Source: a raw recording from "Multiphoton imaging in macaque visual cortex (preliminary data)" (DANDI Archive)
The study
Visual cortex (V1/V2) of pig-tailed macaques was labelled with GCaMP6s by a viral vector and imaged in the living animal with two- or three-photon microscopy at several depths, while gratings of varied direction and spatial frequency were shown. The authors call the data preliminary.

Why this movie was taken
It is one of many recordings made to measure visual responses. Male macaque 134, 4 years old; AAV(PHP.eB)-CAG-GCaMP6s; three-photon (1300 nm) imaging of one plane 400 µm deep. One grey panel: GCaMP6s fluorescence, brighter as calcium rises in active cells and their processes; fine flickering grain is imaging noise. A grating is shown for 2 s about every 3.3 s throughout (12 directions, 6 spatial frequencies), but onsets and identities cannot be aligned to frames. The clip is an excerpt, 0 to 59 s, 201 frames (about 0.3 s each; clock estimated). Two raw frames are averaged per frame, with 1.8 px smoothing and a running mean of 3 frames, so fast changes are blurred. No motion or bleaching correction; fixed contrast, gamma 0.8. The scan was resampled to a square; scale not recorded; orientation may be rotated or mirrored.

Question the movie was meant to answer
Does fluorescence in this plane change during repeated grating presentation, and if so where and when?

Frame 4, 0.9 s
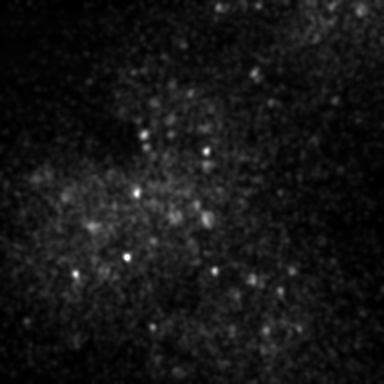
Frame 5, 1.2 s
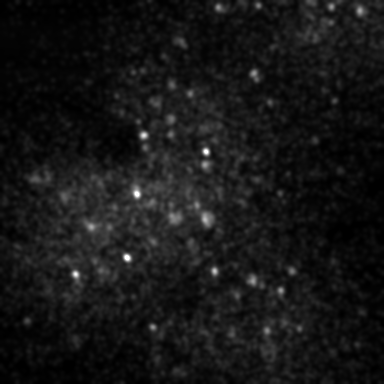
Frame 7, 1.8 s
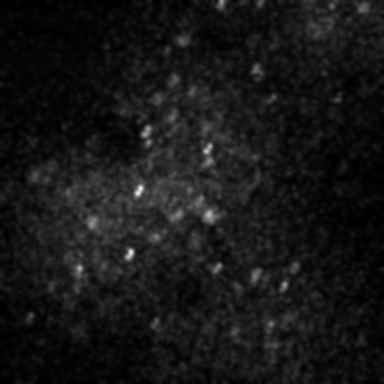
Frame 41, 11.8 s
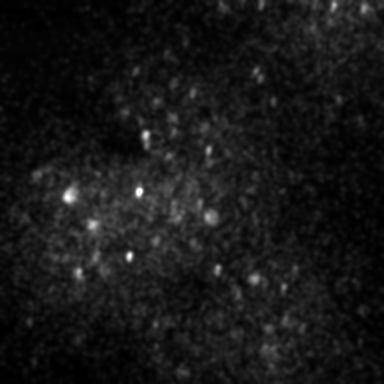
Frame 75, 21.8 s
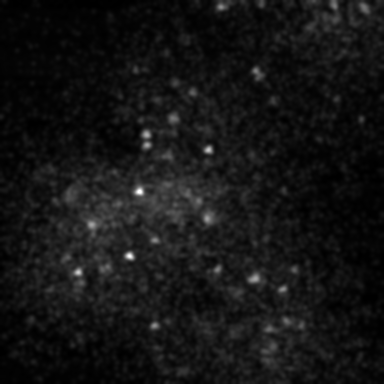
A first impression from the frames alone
One cell completes a large, isolated calcium transient while the depth-sensitive pair argues against refocusing. Seen: the left soma is barely above the haze at 8.3 s, is rising at 10.0 s, is among the brightest objects at 11.8 s, fades at 13.3 s and is almost lost by 15.0 s. It never comes close to that brightness again. The close pair beside the dark tract, whose lower member strengthens when the plane shifts, shows a weak lower member both at 11.8 s and at 16.8 to 18.3 s. The focal depth was therefore probably similar, yet the soma's brightness differed greatly. Established: GCaMP6s rises while spikes admit calcium and decays over about a second or more once spiking stops. Inference: this is a real spike-driven event. A single strong event across roughly 18 gratings fits sharp selectivity, but a rare spontaneous burst fits equally well.

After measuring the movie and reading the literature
One nerve cell flashes once during grating viewing
One nerve cell in a monkey's visual cortex brightened strongly once in a minute and faded over a few seconds, most likely a burst of activity, but whether the visual stimulus caused it is unknown.

What could not be shown comes first. There is no depth stack and no usable stimulus timing, so refocusing cannot be strictly excluded and the cause of the event is untested. My two indirect focus tests failed their control: neither follows the close pair that the first reader took as a depth gauge. That pair's ratio itself fell from 0.80 to 0.28 during the event, so it does not show a constant plane.

What is seen is clear. One soma, 1 of 94 objects, goes from about 20 units at frame 32 to 150 at frame 41 (11.8 s) and back to 25 at frame 52; its highest value elsewhere is 59. The brightening is round and soma-sized, 11.4 px across, where a dim body is visible before and after. The other 93 objects changed by a median of 1.7 units against 119 here, and dark areas by at most about 1 unit. Frames with a matching lateral shift leave the soma at or below 50. A change of plane or of laser power that lit one soma and left 93 neighbours, many of them smaller puncta, unaltered is unlikely. I put a spike-driven GCaMP6s transient at 90%.

Processing could blur but hardly create this. Two-frame averaging and the three-frame running mean would turn a one-frame spike into one about 3 frames wide; the event is 7 frames wide at half maximum. The true rise may be faster than it looks, and the peak may be slightly clipped. The excerpt is 406 of 8073 raw frames, so 'single' describes this minute only.

Is it evoked? The surrounding haze peaked at the same time: pooled over three regions, 1 of 24 maxima, p=0.025; single regions give 0.025-0.076 and a second soma 0.11. Three events fit the 3.3 s grating period (p=0.045, uncorrected), but the test fails in all five other movies. Grating response against spontaneous burst is near even, and selectivity cannot be read from one event.

The same cell could not be found in two same-animal movies. The detector has hits in 3 of 5 movies, but only 1 of those 9 hits is both complete and plainly a ring-shaped soma, so I do not claim such events are general here.

The record reports no trace and searches found no paper. The nearest work opened, PMC6101413, already shows GCaMP grating responses in macaque V1; PMC5953536 shows rare strong ones. Only the preparation differs. The decisive next step is to align the stimulus log over the full file and acquire a depth stack.

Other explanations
Refocusing or axial motion: about 7%. For: no z-stack, pair ratio changes during the event, indirect tests lack a positive control. Against: 93 other objects barely change, and somata are less sensitive to small axial shifts than synapses (PMC7318612).
Lateral motion: about 1%; shift-matched frames stay at or below 50.
Laser gain or offset: below 1%; three dark areas change by at most about 1 unit.
Noise, averaging, smoothing or neuropil spill: about 1%; z 10.8, width 7 frames, signal survives local subtraction.
Within real activity:
- Grating response, about 55%. For: pooled haze of three regions has its largest peak at the event (1 of 24 maxima; 5-frame-window p=0.025). Weak: single regions give p=0.076, 0.025 and 0.076, and the second soma p=0.11 (rank 4). Three half-rise times fit 3.3 s (R=1.00, p=0.045), but uncorrected, and the same test fails in 5 of 5 other movies (p 0.29-1.0). Haze shows no dominant 3.3 s rhythm.
- Spontaneous or state-linked burst, about 45%; a haze rise fits this too.

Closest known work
Nearest: PMC6101413 (opened in passages): GCaMP5/GCaMP6s two-photon imaging in macaque V1; robust responses to drifting gratings with orientation selectivity. Same: GCaMP6s somatic transients in macaque visual cortex during gratings. Differs: two-photon, rhesus, known stimulus times, repeated trials.
PMC5953536 (opened in passages): GCaMP5 in macaque V1; about 0.5% of cells respond strongly to a given natural image and most cells to few images. Same: rare strong responses. Differs: natural images, aligned trials.
PMC6329792 (opened in passages): 1300 nm three-photon GCaMP6s grating responses in awake mouse V1. Same method and indicator; different species.
PMC8382832 (opened in passages): one-photon GCaMP6s microendoscopy of macaque V1, orientation tuning.
PMC8060029 (opened in passages): GCaMP6 signal against spikes in mouse V1, roughly linear for 1-5 spikes.
PMC7318612 (opened in passages): z-motion artefacts, worse for synapses than somata.
Left as new: only the preparation (three-photon, pig-tailed macaque), not the biology.

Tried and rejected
Pair ratio as depth gauge: unvalidated; 0.80 to 0.28 during the event, and no other measure follows it.
Plane similarity and the 93-object model as focus tests: failed their positive control; no longer used as proof.
Haze coincidence: my earlier frame-rank figure overstated it because the traces are autocorrelated; the window test gives 0.025-0.11.
Do other objects' maxima fall on haze peaks: p=0.08 (3 objects), 0.12 (7 objects), not significant.
Stimulus-period locking: three events, uncorrected; absent in 5 of 5 other movies.
Finding the same field in the two same-animal movies: no match.

